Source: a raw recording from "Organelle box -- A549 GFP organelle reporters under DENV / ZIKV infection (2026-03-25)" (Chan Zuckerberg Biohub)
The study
Live A549 human lung adenocarcinoma cells, each well carrying one GFP-tagged organelle marker, were imaged in 3D every 6 h on a spinning-disk confocal, in two uninfected wells, a dengue-infected well and a Zika-infected well.

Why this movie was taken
It is one field of many in a systematic collection of markers and conditions, not chosen for an event. This is well D3, given Zika virus; the dose is not stated. Left panel: GFP-tagged ACTB, a marker for the actin cytoskeleton, as a maximum projection that may not span the cells' whole depth, shown with gamma 0.7 and fixed contrast; the brightest parts can saturate. Right panel: label-free phase of the same field, one plane, reconstructed from brightfield. No channel reports which cells are infected. There are 4 frames, at 0, 6, 12 and 18 h after the first; filming began a few hours after virus was added, exact delay not given. Scale 0.353 µm per pixel, each panel about 210 µm wide. Cells can move, divide or detach unseen between frames. No correction for bleaching, drift or focus was added. Fields of one well may overlap and are not independent replicates.

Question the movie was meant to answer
Over 18 h in a Zika-exposed well, do the GFP-actin signal, cell shape or cell cover change, and how does this compare with the uninfected and dengue wells?

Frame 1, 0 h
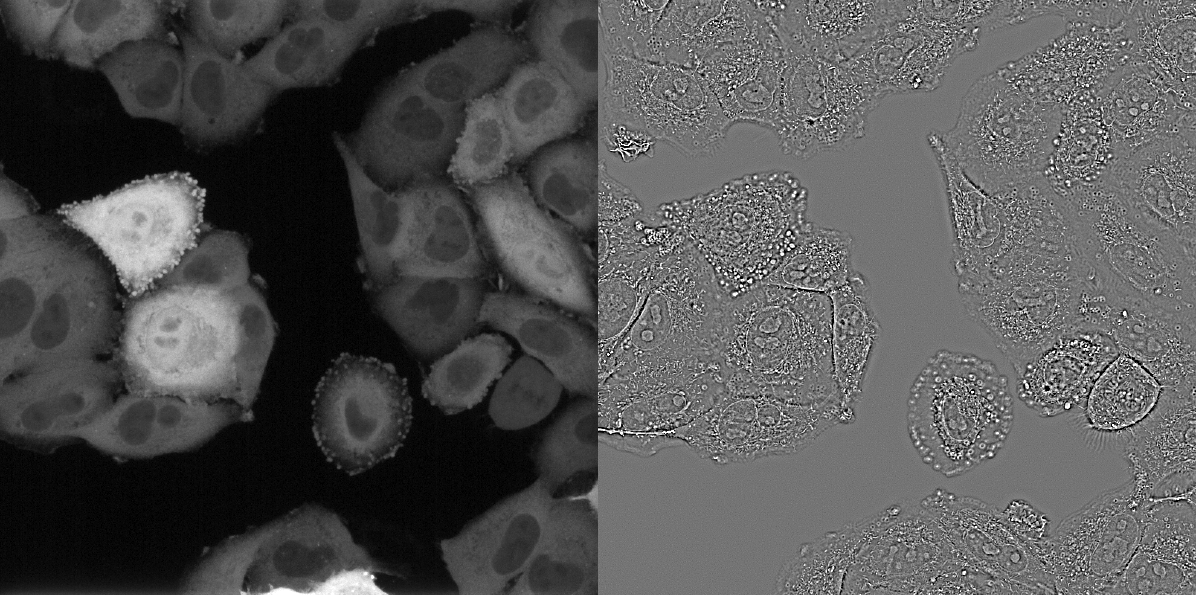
These A549 cells are epithelial-like lung carcinoma cells that grow as flat islands, and their shape depends on actin cycling between soluble monomers and filaments that push out edges, anchor adhesions and brace junctions. GFP-ACTB reports both pools. Here most cells show a diffuse cytoplasmic signal with dark nuclei and few distinct fibres, so much of the visible tag is probably monomer or fine, unresolved mesh. In other work, Zika virus replicates on remodelled ER membranes, and A549 cultures given a high dose begin to round at about 24 h and detach by about 60 h [PMC9431523]; this series asks whether actin, shape or cover shifts over 18 h.

Only hours after virus addition, the islands are still spread and attached, with open substrate between them. Tag level varies from very bright to undetectable: beside the upper and lower islands, phase shows flat, healthy-looking cells with almost no GFP, so a GFP-dark area is not always empty. Two neighbouring cells carry far more GFP-ACTB, which also fills their nuclei but spares the nucleoli, perhaps through overexpression or altered nuclear transport. The brighter of these, a lone cell in the gap and two cells of the right island are fringed with actin-containing knobs, also visible in phase, probably blebs or bulbous protrusions of stressed or retracting cells. Beside the right-hand island, a rounded cell is in mitosis, probably metaphase: its nucleus is gone, a thin plate of chromosomes excludes the tag, and retraction fibres still anchor it. None of this identifies infection.

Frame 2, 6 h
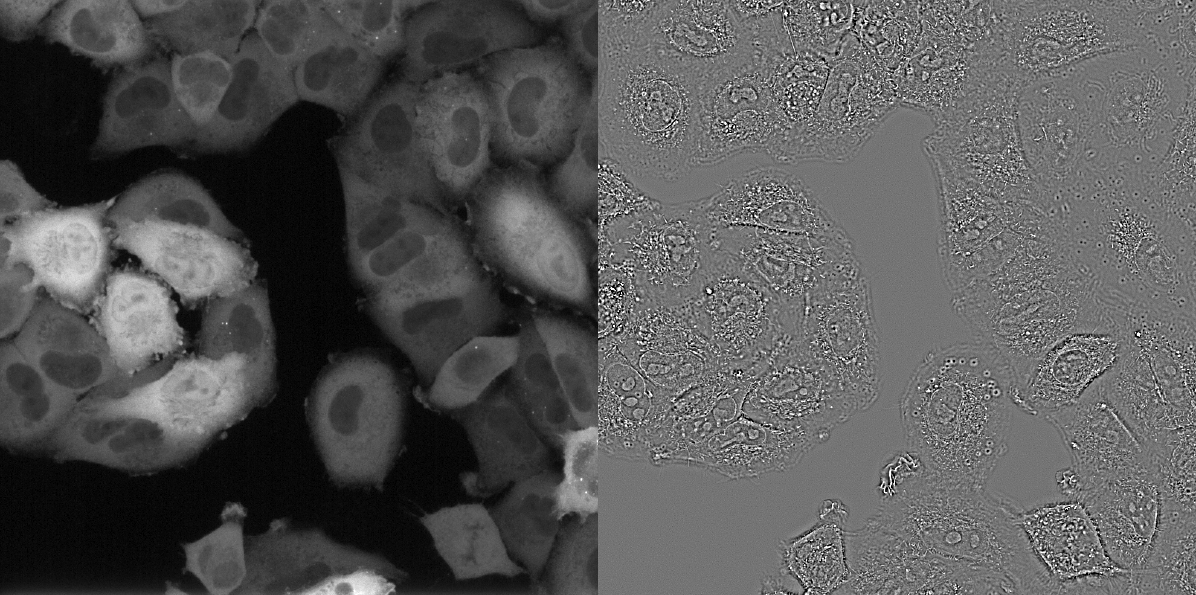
The high-expressing pair has probably divided. Where two cells of about 1,050 µm² each carried far more GFP-ACTB, four of about 620-740 µm² now sit inside the left island, all with tag-filled nuclei and spared nucleoli. Two unseen divisions within 6 h would explain the number, size and shared phenotype, and inheritance of the tag level would point to a stable, cell-intrinsic expression difference rather than a response to virus. Migration from outside the field remains possible. These cells have ragged, finger-like edges with dark gaps between some of them, perhaps from incomplete respreading or junction formation.

The beaded fringe seen at 0 h has largely gone, and the lone cell now has a smoother actin outline, though phase still shows some round knobs. That recovery weakens my reading of them as a sign of lasting stress. The lone cell is also no longer isolated: phase shows it touching a spread, nearly tag-free cell of the lower island.

The cell cycle continues. The mitotic cell of 0 h is gone and flat cells occupy its place, consistent with exit from mitosis, while another cell at the edge of the lower right group has lost its nucleus and shows an irregular, tag-excluding band of chromosomes.

The upper and right islands have merged and cell cover has risen from about 76% to 84% of the field, with no widespread rounding or actin collapse.

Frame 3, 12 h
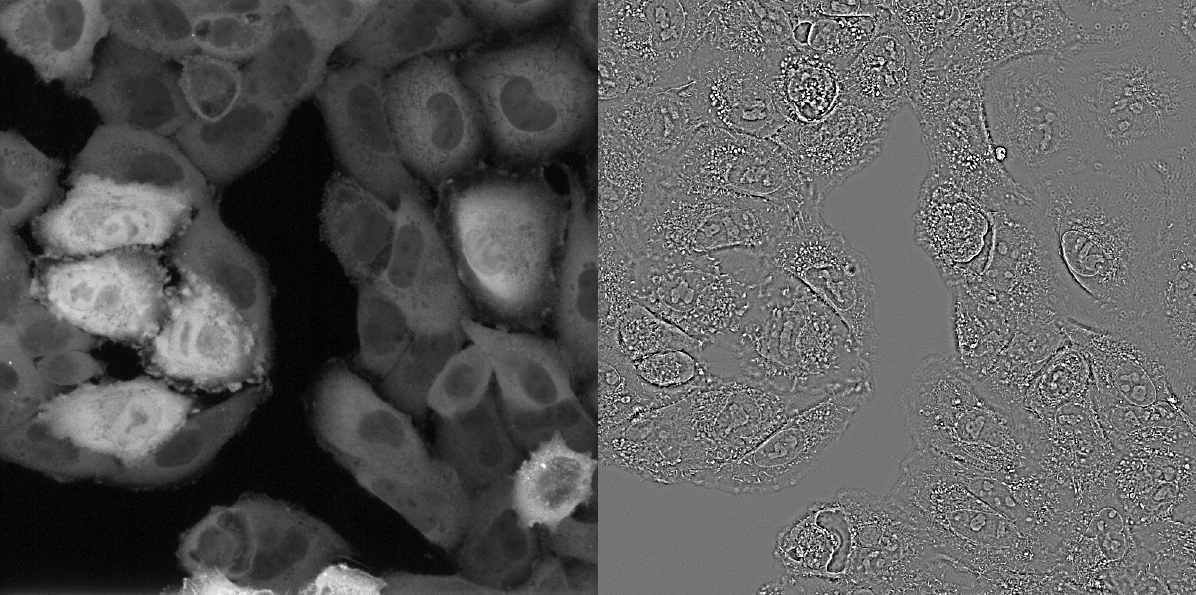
The islands are still spreading and joining, so cell cover grows rather than falls, to about 88% of the field. The left and upper islands have now met along their facing edges, partly through a flat, nearly tag-free cell between them that phase shows and GFP-ACTB does not. The formerly lone cell has elongated and lies along other cells, narrowing the open substrate. Most cells keep the same diffuse GFP-ACTB with dark nuclei, so there is no general actin collapse.

Four high-expressing cells remain in the left island with tag-filled nuclei and spared nucleoli, making this a lasting trait, though still no sign of infection. High tag alone does not explain it: an equally bright cell in the lower right group keeps its nucleus about half as bright as its cytoplasm. The four cells' margins are again knobby and gaps persist between them, which weakens incomplete respreading after division as the cause; excess tagged actin may instead disturb their edges or adhesion.

A few cells have become compact and sharply outlined. At the bottom, one round body lies within or against a flatter neighbour, with a crescent-shaped space beside it, and in the upper island a rounded cell is ringed by a rim of GFP-actin. A body beside a crescent-shaped space resembles the cell-in-cell figures of entosis in other epithelial cancers [PMC7563411], but overlap, a vacuole or early death would look similar, and one plane cannot decide.

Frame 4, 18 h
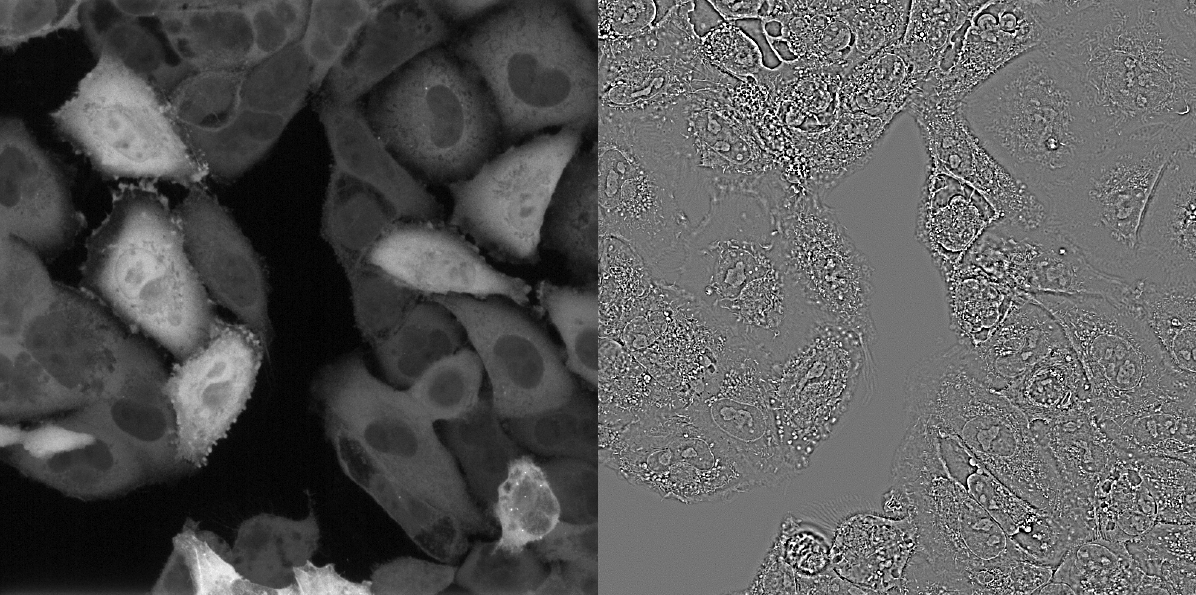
The islands stop closing up and rearrange, and more cells turn compact. In the left island the high-expressing cells have pulled apart, one now touching the upper island, and narrow gaps with small bare patches have opened between neighbours. Knobs line their edges and fine fibres trail from the outer margin, so some edges are probably retracting while others stay anchored. Three of the four cells remain clear; a thin bright sliver may be the fourth, narrowed, or another cell. Cover is unchanged since 12 h at about 88%, so local retraction balances spreading.

In the right island, one large, domed bright cell has been replaced by two somewhat smaller ones of similar tag level, also with tag-filled nuclei, probably daughters of an unseen division, though migration is possible.

The clearest change is in phase: coarse, high-contrast texture covers about 17% of the cell area, up from 8% at 12 h. Smooth, sharply bounded spaces that exclude GFP-ACTB lie in the upper island and cap both ends of a compact body beside the formerly lone cell, and dark round holes appear in the bright lower right cell. At the bottom, where the crescent figure was, a dense round body sits beside a compact cell with trailing retraction fibres. These spaces could be vacuoles, gaps or cell-in-cell figures; Zika causes ER-derived vacuoles in other work [PMC6971992], but no marker here identifies them. Most cells keep diffuse GFP-ACTB and stay attached, so there is no general actin collapse.

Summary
A549 islands spread when actin polymerisation pushes out their free edges, and hold together through actin-braced junctions and adhesions. GFP-ACTB reports both monomer and filament, and in most cells it stays diffuse with dark nuclei, so filament turnover itself is not visible. A few cells carry almost no tag and show only in phase.

At 0 h the islands were separated by open substrate, several cells had knobby fringes, and one cell was in mitosis. By 6 h the upper and right islands had merged, the lone cell's fringe had smoothed and it touched a nearly tag-free neighbour, and a second mitotic cell had appeared. Two high-expressing cells had become four, probably by unseen divisions.

By 12 h the left and upper islands had met and the first compact, sharply outlined cells had appeared, one beside a crescent-shaped space. By 18 h the left island had loosened, with trailing fibres suggesting local retraction, and more cells were compact or bordered by smooth, tag-free spaces. Most cells were still attached. The system grew and joined for 12 h, then rearranged while some cells compacted.

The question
The movie answers the question partly. GFP-ACTB showed no general collapse or shift into obvious fibres; typical cell signal changed by less than 10%, and the striking brightness differences were between cells and already present at 0 h. Cover rose from about 76% to 84%, then 88% at both 12 and 18 h. Shape changed most: coarse, high-contrast phase texture, which rises as cells round up or gain sharp-edged spaces, went from 5% and 2% of cell area at 0 and 6 h to 8% and 17% at 12 and 18 h.

In the fields compared, cover over 18 h also rose in a second Zika field (51% to 70%), two fields of one uninfected well (49% to 70% and 72% to 98%) and a dengue field (62% to 77%), so Zika exposure did not stop spreading. Knobby fringes occur in uninfected wells too. The coarse phase texture differs: at 18 h it reached 17% and 10% in the two Zika fields but 2-3% in the two uninfected fields and 4% in the dengue field. This fits early virus-induced shape change, but it is only a few fields, one well per virus, with a single phase plane; the second uninfected well was out of focus, infection is unmarked and dose unknown. Cause is therefore not shown.

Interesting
1. Four high-expressing cells, probably one or two lineages, have tag-filled nuclei and knobby margins. Tag level alone does not explain this: an equally bright cell in this field, and bright cells in an uninfected well, keep darker nuclei. Some cells may have altered actin import or export, or carry free GFP. In keratinocytes, actin forced into the nucleus weakens focal adhesions and contractility [PMC5030641]. The trait is clear, the cause uncertain. Sort such cells without virus, then stain endogenous actin, vinculin and cofilin and blot for free GFP.

2. Several nuclei are notched or kidney-shaped, including the lone cell's at 0 and 6 h. In glioma cells, Zika's ER compartment bends the nucleus into a bean shape by 24 h [PMC8699624], but notched and lobed nuclei are also common in the uninfected wells here. Confidence in a viral cause is low. Score nuclear shape blind against NS3 or dsRNA staining, with uninfected controls.

3. Round bodies within or against neighbours at 12 h, and smooth, tag-free compartments at 18 h, appear in this Zika field; a second Zika field also has compact, sharply outlined cells at 18 h, while the uninfected fields in focus show mainly mitotic rounding. They could be engulfed cells, gaps or ER-derived vacuoles. The structures are visible, their identity uncertain. Use the full 3D stack with ER, membrane, LAMP1 and death markers, imaged every few minutes, with a viral stain at the end.

